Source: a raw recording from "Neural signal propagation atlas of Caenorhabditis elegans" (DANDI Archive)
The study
The authors activate single head neurons of immobilized, awake C. elegans one at a time with a cell-sized two-photon spot, usually about every 30 s, while imaging calcium across the head, to map how activity passes between neurons and compare this with the anatomical wiring.

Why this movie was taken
It is a 59 s excerpt of one of many recordings collected for the atlas, not chosen for its content. The worm is a young adult, wild-type background (AML462), expressing nuclear GCaMP6s (brighter with more calcium) and the light-activated actuator GUR-3/PRDX-2 throughout its neurons. Left: fluorescence; small spots are neuronal nuclei, much larger blobs probably not neurons. Right: change from the first 7 s, orange up, blue down, saturating at ±100%, each frame averaged with the one before. Each frame is a maximum projection of about 25 spinning-disk planes, 2 volumes/s, so depth is lost. Motion and bleaching are uncorrected; movement gives paired orange and blue edges. Pulses at 7.4-7.9 s (68% from left, 25% from top of each panel) and 38.2-38.7 s (45%, 64%) were aimed at unidentified neurons. A ring marks the aim from 3 s before each pulse, red during it; a flash only then may be laser artefact. Scale not recorded; orientation may be rotated or mirrored.

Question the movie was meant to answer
Does calcium change in the targeted neuron or in other neurons after each pulse, and if so where, when and in which direction?

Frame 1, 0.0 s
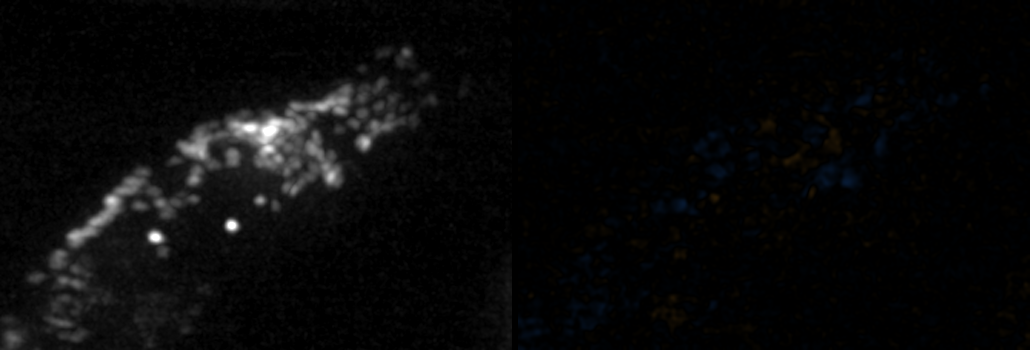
The head nervous system of a young adult worm is at rest before any stimulation. Its neurons form ganglia around the nerve ring, where their unlabelled neurites exchange signals through chemical synapses and gap junctions, while neuropeptides can also act at a distance. Most C. elegans neurons signal with graded voltage changes, and calcium entering through voltage-gated channels is the main readout here. Because GCaMP6s is confined to nuclei, each spot is one neuron's nucleus and its signal lags and smooths the electrical event.

The crowded nuclei are probably the ganglia around the ring, with a looser group toward one end, perhaps the nose, and a chain trailing the other way. Two bright nuclei sit apart from the crowd; their brightness could reflect high calcium or strong expression.

The two-photon spot will activate GUR-3/PRDX-2 in one neuron, which should depolarize it and raise its calcium. The first target lies where the crowded ganglia meet the looser group; the second coincides with one isolated bright nucleus. Followers could rise, fall or stay silent.

For now, the neurons differ only faintly from their early baseline, with weak, scattered increases and decreases. These could be spontaneous activity, slight movement or noise, and no coordinated response is evident.

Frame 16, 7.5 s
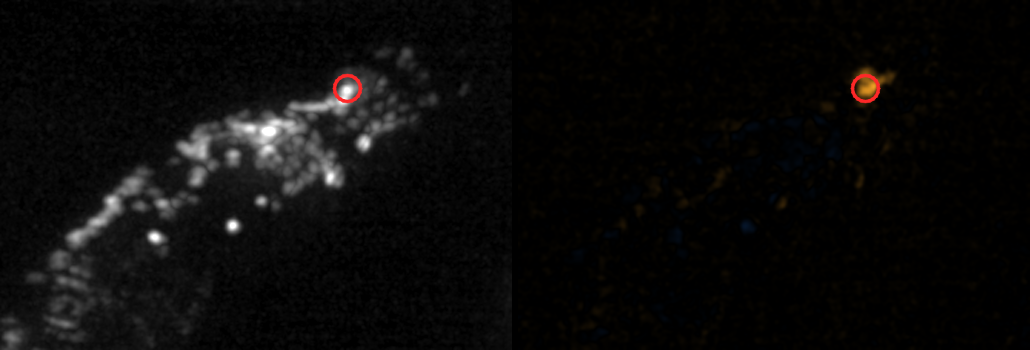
The first targeted neuron is now receiving its pulse, and its nucleus brightens strongly where it was near baseline at 6.0 s. The light should engage GUR-3/PRDX-2, a receptor and peroxiredoxin pair from the worm's own light and hydrogen peroxide sensing, and probably depolarize the cell so that calcium enters through voltage-gated channels and spreads to the nucleus. That route usually takes about a second or longer to show in nuclear GCaMP6s, so a jump this early in the pulse may be largely fluorescence excited by the laser itself. The spill just outside the aim, toward the looser group, could likewise be stray light or a close neighbour. Calcium that outlasts the pulse would settle it.

Before the pulse the other neurons stayed quiet, with only weak flicker and paired edges from slight movement. The faint decreases in the crowded ganglia and one isolated nucleus are of similar size, so no follower has clearly responded, and synaptic spread would barely have had time to register.

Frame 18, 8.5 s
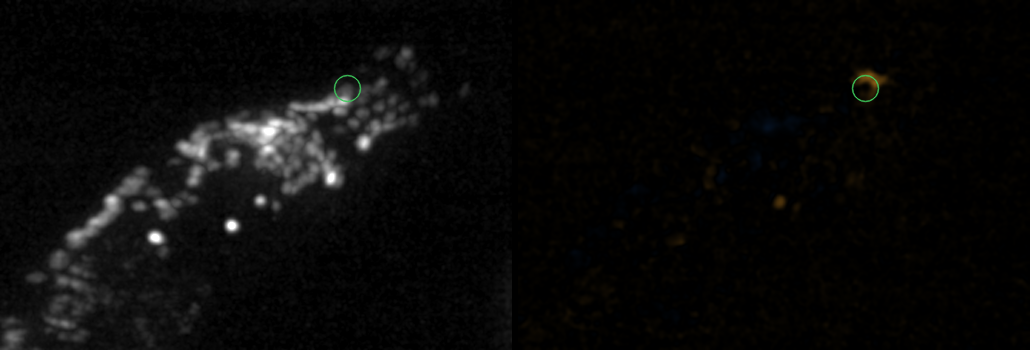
The first targeted neuron has lost its flash within about half a second of the pulse ending, which is too fast for calcium clearance. Its nucleus was about three times baseline at 7.5 s, still about one and a half times at 8.0 s, and by 8.5 s is about a fifth below baseline. GCaMP6s releases calcium over a second or more and nuclear calcium drains slowly, so most of the jump was probably laser-excited fluorescence, as suspected.

The rim of increase that remains around the aim and toward the looser group is mostly carried over by frame averaging, because the glow around the target is almost back to its earlier level. It does not show calcium entering the target or its neighbours, so activation is not yet shown.

One small nucleus beside the isolated bright one now shows a modest increase across its whole width. It began as paired edges, so movement may explain it. The crowded ganglia show only weak decreases that were already beginning before the pulse, and no follower is established.

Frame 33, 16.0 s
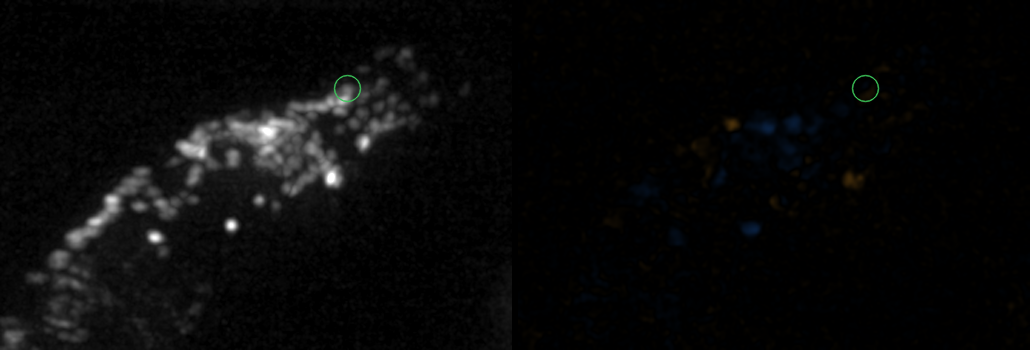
The first targeted neuron shows no lasting calcium rise, so this pulse has not visibly activated it. Its nucleus instead stays about a fifth below baseline from 8.5 s and climbs back by about 16 s. Reversible bleaching of the sensor by the laser or a real dip in calcium could do this, and the recording cannot separate them.

Elsewhere, neurons in the crowded ganglia drift apart. Some in the ganglionic band fall steadily, one by about a third by 16.0 s, but that decline began before the pulse. A nucleus at the rear end of the band rises from about 10 s and is over one and a half times baseline by 16.0 s. It starts 2-3 s after the pulse, so a slow follower cannot be excluded, but with no rise in the target a spontaneous change is more likely. Nuclei by the bright cell at the ganglia's opposite edge gain about a quarter, yet they were already climbing before the pulse.

The isolated nucleus due for the second pulse dims from about 11 s, and the other isolated one dims weakly with it, which suggests movement in depth. The small neighbour's rise fades and returns, so it looks like movement or flicker.

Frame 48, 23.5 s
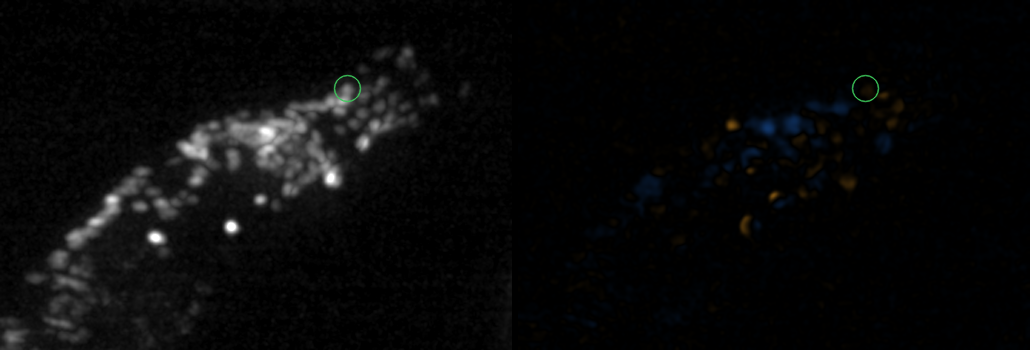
The head neurons show no clear delayed response to the first pulse; instead, slow, local changes keep growing in the ganglia. The target stays within about a tenth of baseline 16 s after its pulse, where a strong response would normally have shown itself.

Two or so neighbouring nuclei in the ganglionic band keep falling and have lost close to half their signal by 23.5 s, while the nucleus at the band's rear end holds at about 1.7 times baseline. A pair of nuclei farther forward also begins to rise from about 17 s. These trends keep their sign and place as other cells jitter, so slow changes in resting calcium are probable; immobilized worms are known to show slow population activity (PMC8439659). Bleaching alone would not raise some cells as others fall. The row leading to the target also declines from about 14 s, too late and gradual to credit to the pulse.

The isolated nucleus due for the second pulse recovers by 17.0 s, then alternates between weak dimming and one-sided edges at 18.5 and 23.5 s, so its earlier dimming was probably movement rather than falling calcium.

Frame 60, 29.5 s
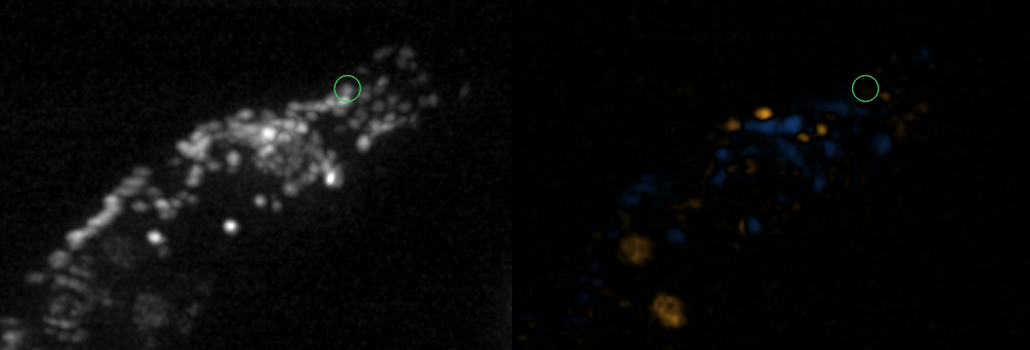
Two large bodies behind the ganglia, probably not neurons, brighten sharply about 21 s after the pulse, while the targeted neuron stays near baseline. The one nearer the nerve chain begins at about 28.0-28.5 s and the other follows by 29.0 s. Their size and the dark patches in one suggest large nuclei, perhaps of anterior intestinal cells with leaky GCaMP6s expression. The intestine is known to have calcium waves that pace defecation and spread from posterior to anterior (PMC9374441), so this could be one reaching the front. Movement in depth is a weaker alternative, since most nearby neurons do not brighten with them. The delay argues against a response to the pulse.

In the ganglionic band, a neuron above the falling pair has been climbing since about 26 s and is about twice its baseline by 29.5 s. This gradual start suits a spontaneous calcium rise. A nucleus between the band and the isolated cells also brightens by about 80% at 25.5-26.0 s and fades over the next few seconds, the shape of a short calcium transient. Both isolated nuclei brighten briefly at the same moment, by smaller amounts, so shared movement or uneven sampling may contribute.

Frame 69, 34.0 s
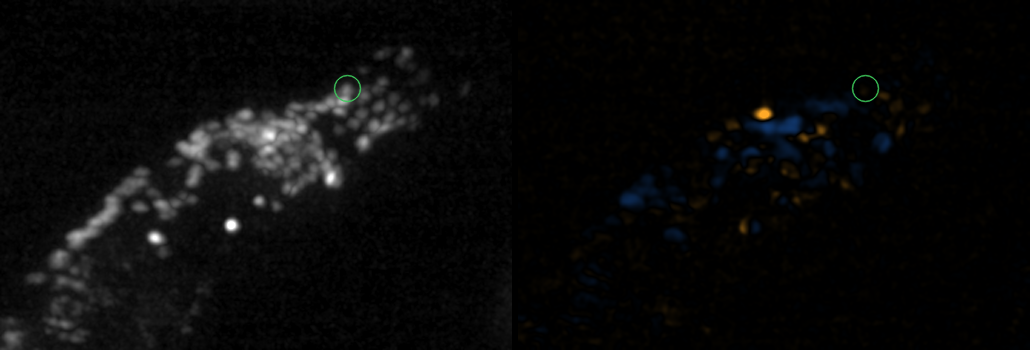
The two large bodies behind the ganglia complete a brief, shared transient. They stay bright through 31.0 s, fade from 32.0 s with the one nearer the nerve chain slightly ahead, and are close to baseline by 34.0 s. Nearby neurons do not rise and fall with them. A rise and clearance within about 5 s suits a calcium pulse in leaky-expressing intestinal cells, though movement in depth remains possible.

In the ganglionic band, the climbing neuron steepens its rise and exceeds twice its baseline from about 31 s. A climb spread over several seconds makes a spontaneous depolarization more likely than flicker, and at over 20 s after the pulse it is hard to credit to the stimulus. The nucleus just to its rear, raised for much of the recording, weakens unevenly but is still about half above baseline, while adjacent nuclei stay low. As this neuron switches on, a nucleus in the trailing chain loses about 40% of its signal from about 26 s onward. The fall is progressive and fills the nucleus while the chain barely moves, so calcium is probably dropping there.

The first target stays quiet. The second target shows edges that switch sides, so it is shifting rather than clearly changing calcium before its pulse.

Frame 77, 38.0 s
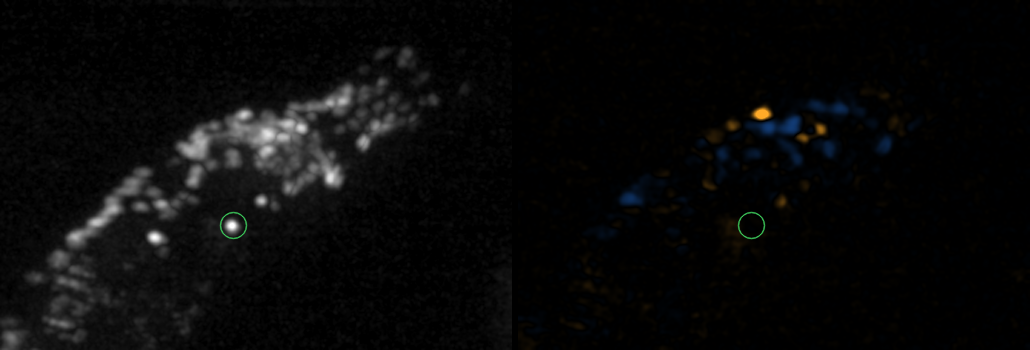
The second targeted neuron is quiet just before its pulse: its nucleus sits near baseline from 35.5 to 37.5 s, without the side-switching edges seen earlier. Its later change can therefore be judged against a steady start, although the nucleus is already very bright, which may limit how much further rise can be seen. At 38.0 s a faint, diffuse haze appears beside it rather than in it. This shape does not suit a nuclear calcium signal, and is probably stray light or tissue fluorescence if the volume overlaps the start of the pulse.

In the ganglionic band, the active neuron holds a plateau of roughly two and a half times baseline, reached between about 31 and 35 s. Such a plateau suits a sustained spontaneous depolarization better than a brief calcium pulse. Its low neighbours stay low, a pair of nuclei farther forward stays raised, and the chain nucleus has lost nearly half its signal. A different nucleus, farther to the rear than the one that rose earlier, has begun a slow climb since about 33 s and is up by about a quarter. These trends all predate the second pulse, so that pulse did not start them.

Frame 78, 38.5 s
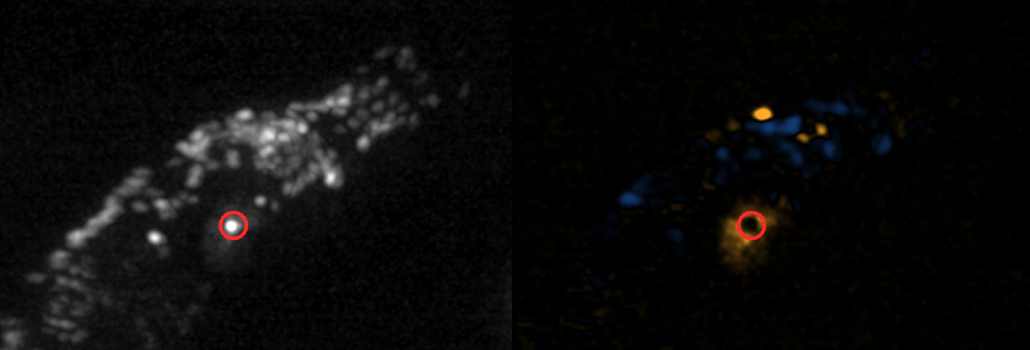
The second targeted neuron is now receiving its pulse, but its nucleus stays near baseline while a broad haze spreads around it, strongest on the side away from the ganglia. The haze is several nuclei wide and has no cell-shaped border, so it is probably tissue fluorescence excited by the laser and scattered, not calcium in neurons. It grew from the faint glow at 38.0 s, which supports that glow being the start of the pulse. The target was already very bright, so the same added light would barely change it in proportion. A calcium rise could also be hidden if its GCaMP6s is near saturation, or may simply not have reached the nucleus yet.

No follower has appeared. The small neighbour's weak rise has broken into paired edges, which favours movement. In the ganglionic band, the active neuron keeps its plateau and its low neighbours stay low, so the pulse has not visibly disturbed these states.

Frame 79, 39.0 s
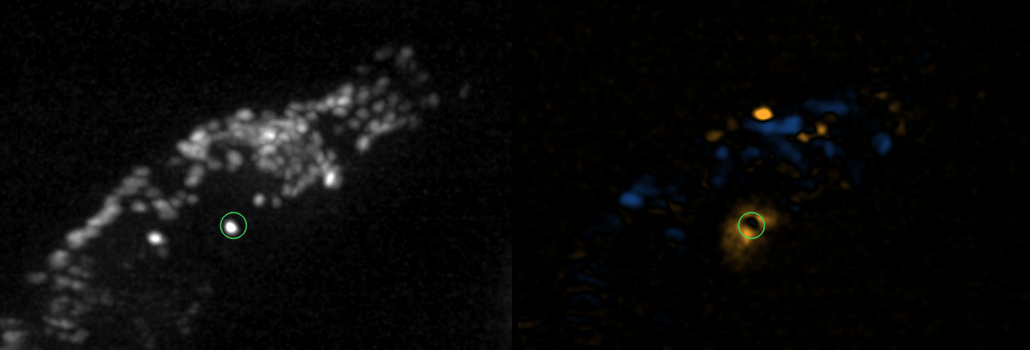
The second targeted neuron shows no certain calcium rise as its pulse ends. The surrounding haze has largely vanished from the raw fluorescence by 39.0 s, and what remains in the change signal is carried over by averaging with the previous frame. Such an abrupt loss confirms laser-excited light rather than calcium, which GCaMP6s would release over a second or more. The nucleus now looks slightly elongated and displaced away from the ganglia, with an increase on that edge only, so it has certainly shifted. It is still early for nuclear calcium, and this very bright cell may have little room to report more.

No follower is established. In the ganglionic band, the active neuron keeps its plateau and its low neighbours stay low. The rearmost nucleus continues the slow climb it began several seconds before the pulse, reaching about half above baseline, while the nucleus between it and the active neuron is declining. Fresh edges in the looser group and trailing chain suggest that the head moved slightly.

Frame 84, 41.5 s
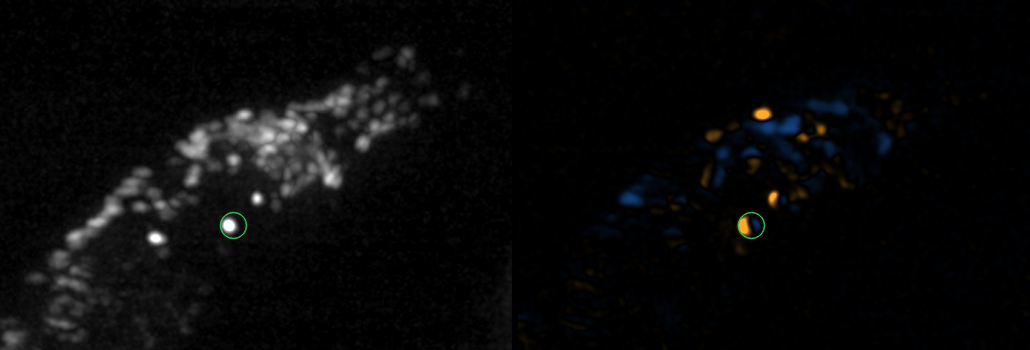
The second targeted neuron is now probably brighter as well as displaced. Its whole-nucleus fluorescence has risen to roughly one and a half times its level before the pulse, while the other isolated bright nucleus is unchanged. The strong increase on the edge away from the ganglia, with a weaker decrease opposite, shows that the cell also shifts, and this pair rotates by 41.5 s. Displacement alone should not add light, and earlier shifts of this nucleus brought no gain, so a calcium rise after stimulation is the better reading. The size is an estimate, because the bright centre exceeds the display range. The rise starts within about a second of the pulse, early for nuclear GCaMP6s, so movement or sampling may add to it.

The small neuron between the target and the ganglia is the first candidate follower. It flickers up at 40.5 s, weakens at 41.0 s, then reaches about 1.7 times baseline at 41.5 s. Its edges show that it also moves. A nucleus between it and the ganglionic band brightens unevenly too, but it had a similar transient before this pulse.

In the ganglionic band, the active neuron's plateau and its neighbours' low state continue unchanged.

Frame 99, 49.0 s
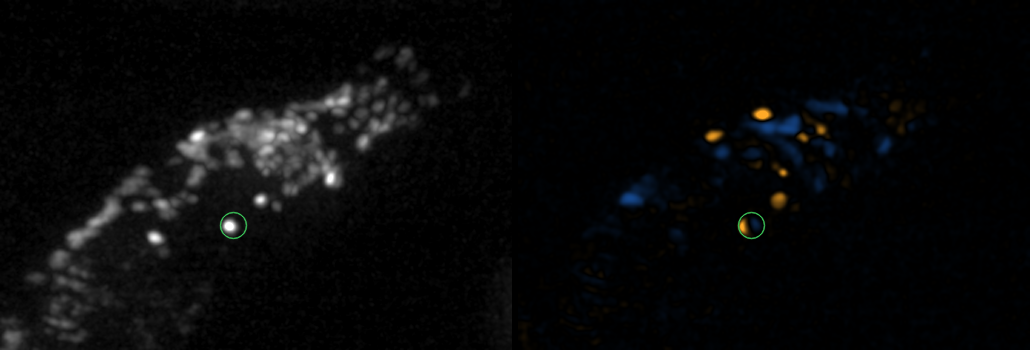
The small neuron between the second target and the ganglia strengthens into the best candidate follower. It reaches about twice its baseline by 43.5 s and stays near there through 49.0 s, about 10 s after the pulse. Its nucleus keeps the same size and no opposing decrease remains, so a sustained calcium rise fits better than a shift. Earlier flickers before the pulse stayed at a third or less when smoothed over a couple of seconds, so this change is clearly larger, although one trial cannot show that the target caused it.

The target itself also stays brighter, falling from its maximum near 42 s to about 1.3-1.4 times baseline by 49.0 s. Its one-sided increase rotates as the cell shifts, yet near 46 s, when the nucleus is almost back at its starting place, it is still about 1.4 times baseline. That supports a modest calcium rise, with the small neuron reaching its plateau after the target.

In the ganglionic band, the active neuron's plateau and its low neighbours persist. The rearmost nucleus keeps climbing at about the pace it had soon before and after the pulse, so a spontaneous rise remains more likely than a response. The nucleus between these two has returned to baseline.

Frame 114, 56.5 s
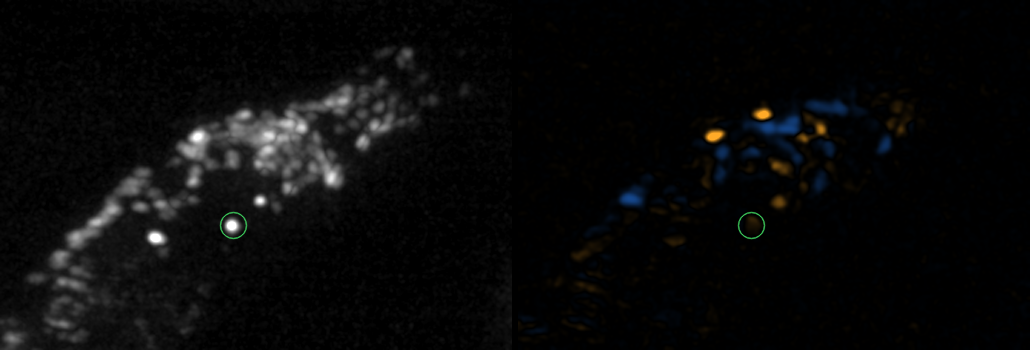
The small neuron between the second target and the ganglia is recovering, about 18 s after the pulse. It holds close to twice its baseline until about 52 s, falls unevenly over the next few seconds, briefly shows paired edges at 55.0 s, and keeps a weak, whole-nucleus rise of about a third at 56.5 s. A plateau followed by a fall over a few seconds suits a calcium transient; movement adds the frame-to-frame swings. It remains a candidate follower, because a single trial cannot exclude spontaneous activity.

The second target declines over the same interval, from about 1.2 times baseline at 50-55 s to near baseline, as its edges rotate and then give way to a faint, even increase at 56.5 s. Its brightening and its displacement therefore end at about the same time, so movement may have contributed, but the whole-nucleus gain and its smooth fall favour a modest calcium transient.

In the ganglionic band, the active neuron has held its plateau for about 25 s and its neighbours stay low. The rearmost nucleus is now at about twice its baseline. It has climbed steadily since before the second pulse, which favours continuing spontaneous activity, though a contribution from the pulse cannot be excluded.

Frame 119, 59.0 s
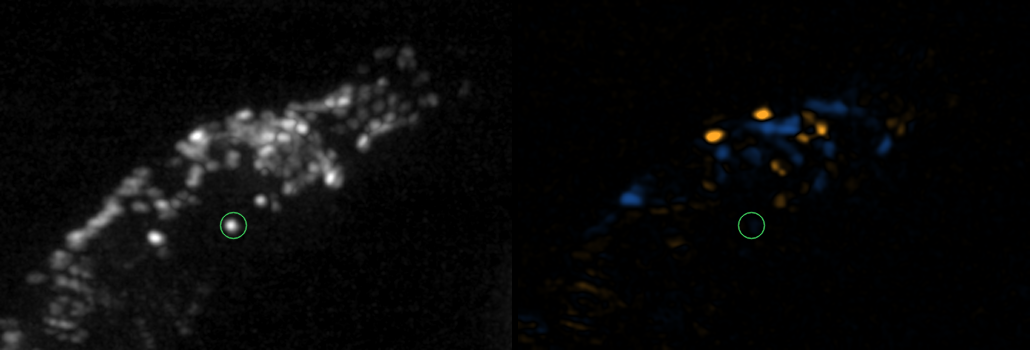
The second targeted neuron ends the recording at or slightly below baseline, about 20 s after its pulse, so its modest brightening has fully cleared. The target, the small neuron beside it and the other isolated nucleus all dim together at 57.0 and 59.0 s. The target and the other isolated nucleus have flickered together throughout, which points to uneven sampling in depth rather than separate calcium events.

The small neuron keeps a weak increase of about a third, which may be the tail of its slow rise. It remains the best, but unproven, follower.

In the ganglionic band, the active neuron and the rearmost nucleus both stay strongly raised while adjacent nuclei and the chain nucleus stay at about half their starting signal. Both rises began before the second pulse, so they are probably spontaneous, sustained activity. The first pulse yielded no calcium rise in its target. The second was followed by a probable modest transient in its target and a larger one in the small neighbour, although movement of both cells and a single trial leave the link uncertain.

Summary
The worm's head neurons signal through synapses, gap junctions and neuropeptides. Calcium entry during depolarization reaches nuclear GCaMP6s with a lag. Light on GUR-3/PRDX-2 should depolarize one chosen neuron, whose partners might then rise or fall.

The first target flashed at 7.5 s, lost the flash by 8.5 s, dipped about a fifth below baseline and recovered by about 16 s, so the flash was probably laser-excited fluorescence. Ganglionic neurons meanwhile drifted apart: some lost about half their signal over the first 30 s, and one rear nucleus was raised from about 10 to 40 s. Two large bodies behind the ganglia, possibly intestinal nuclei, brightened together from about 28.5 to 33 s. One ganglionic neuron climbed from about 26 s to a plateau held to the end, while a chain nucleus fell by about half. A different, rearmost nucleus climbed from about 33 s and joined it.

The second pulse produced a haze at 38.0-38.5 s. The target then shifted and also brightened to roughly one and a half times baseline, recovering by about 57 s. A small neuron nearby doubled by 43.5 s, held to about 52 s and faded.

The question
The movie answers this partly. The first target shows no calcium rise: it was below baseline at 8.5 s and back at 16.0 s. The second target shows a probable modest rise, largest near 42 s and gone by 57 s, while the other isolated bright nucleus stayed level. The target also moved, and its bright centre exceeds the display range, so the size is uncertain. In two other worms of this dataset, targets that clearly responded lost their flash, then rose two to fourfold starting 2-3 s later; the rise here is smaller and earlier.

The best candidate follower is the small neuron between the second target and the ganglia, which reached its plateau after the target's rise. Movement and a single trial leave it unproven. The ganglionic plateau and the rearmost nucleus's climb both began before the second pulse, so it did not start them. No decrease can be tied to either pulse.

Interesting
1. After the second pulse the target and its small neighbour brighten in turn and recover over 15-20 s. The target may excite the neighbour, or both may share a spontaneous event. Confidence is moderate in the brightness changes, low in the link. Both cells also jump more than most nuclei, before and after the pulse, perhaps because they sit in the pharynx. Repeated pulses, sham pulses, worms lacking GUR-3/PRDX-2 and a calcium-insensitive reference would separate these.

2. Ganglionic neurons move to opposite states: one holds high for nearly 30 s as neighbours and a chain nucleus fall. This could reflect plateau potentials, known in some C. elegans neurons (PMC7704255), or mutual inhibition within a spontaneous brain state. I am fairly confident of the changes, less so of any interaction. Identify the cells with NeuroPAL, record for longer and silence one.

3. The two large bodies share a transient of about 5 s, the one nearer the nerve chain leading by about half a second. It could be an intestinal calcium wave reaching the front of the gut; confidence is low to moderate. An intestinal nuclear marker would test identity, and longer recording would show whether it recurs at the defecation rhythm, about 45 s in freely behaving worms (PMC9120479).

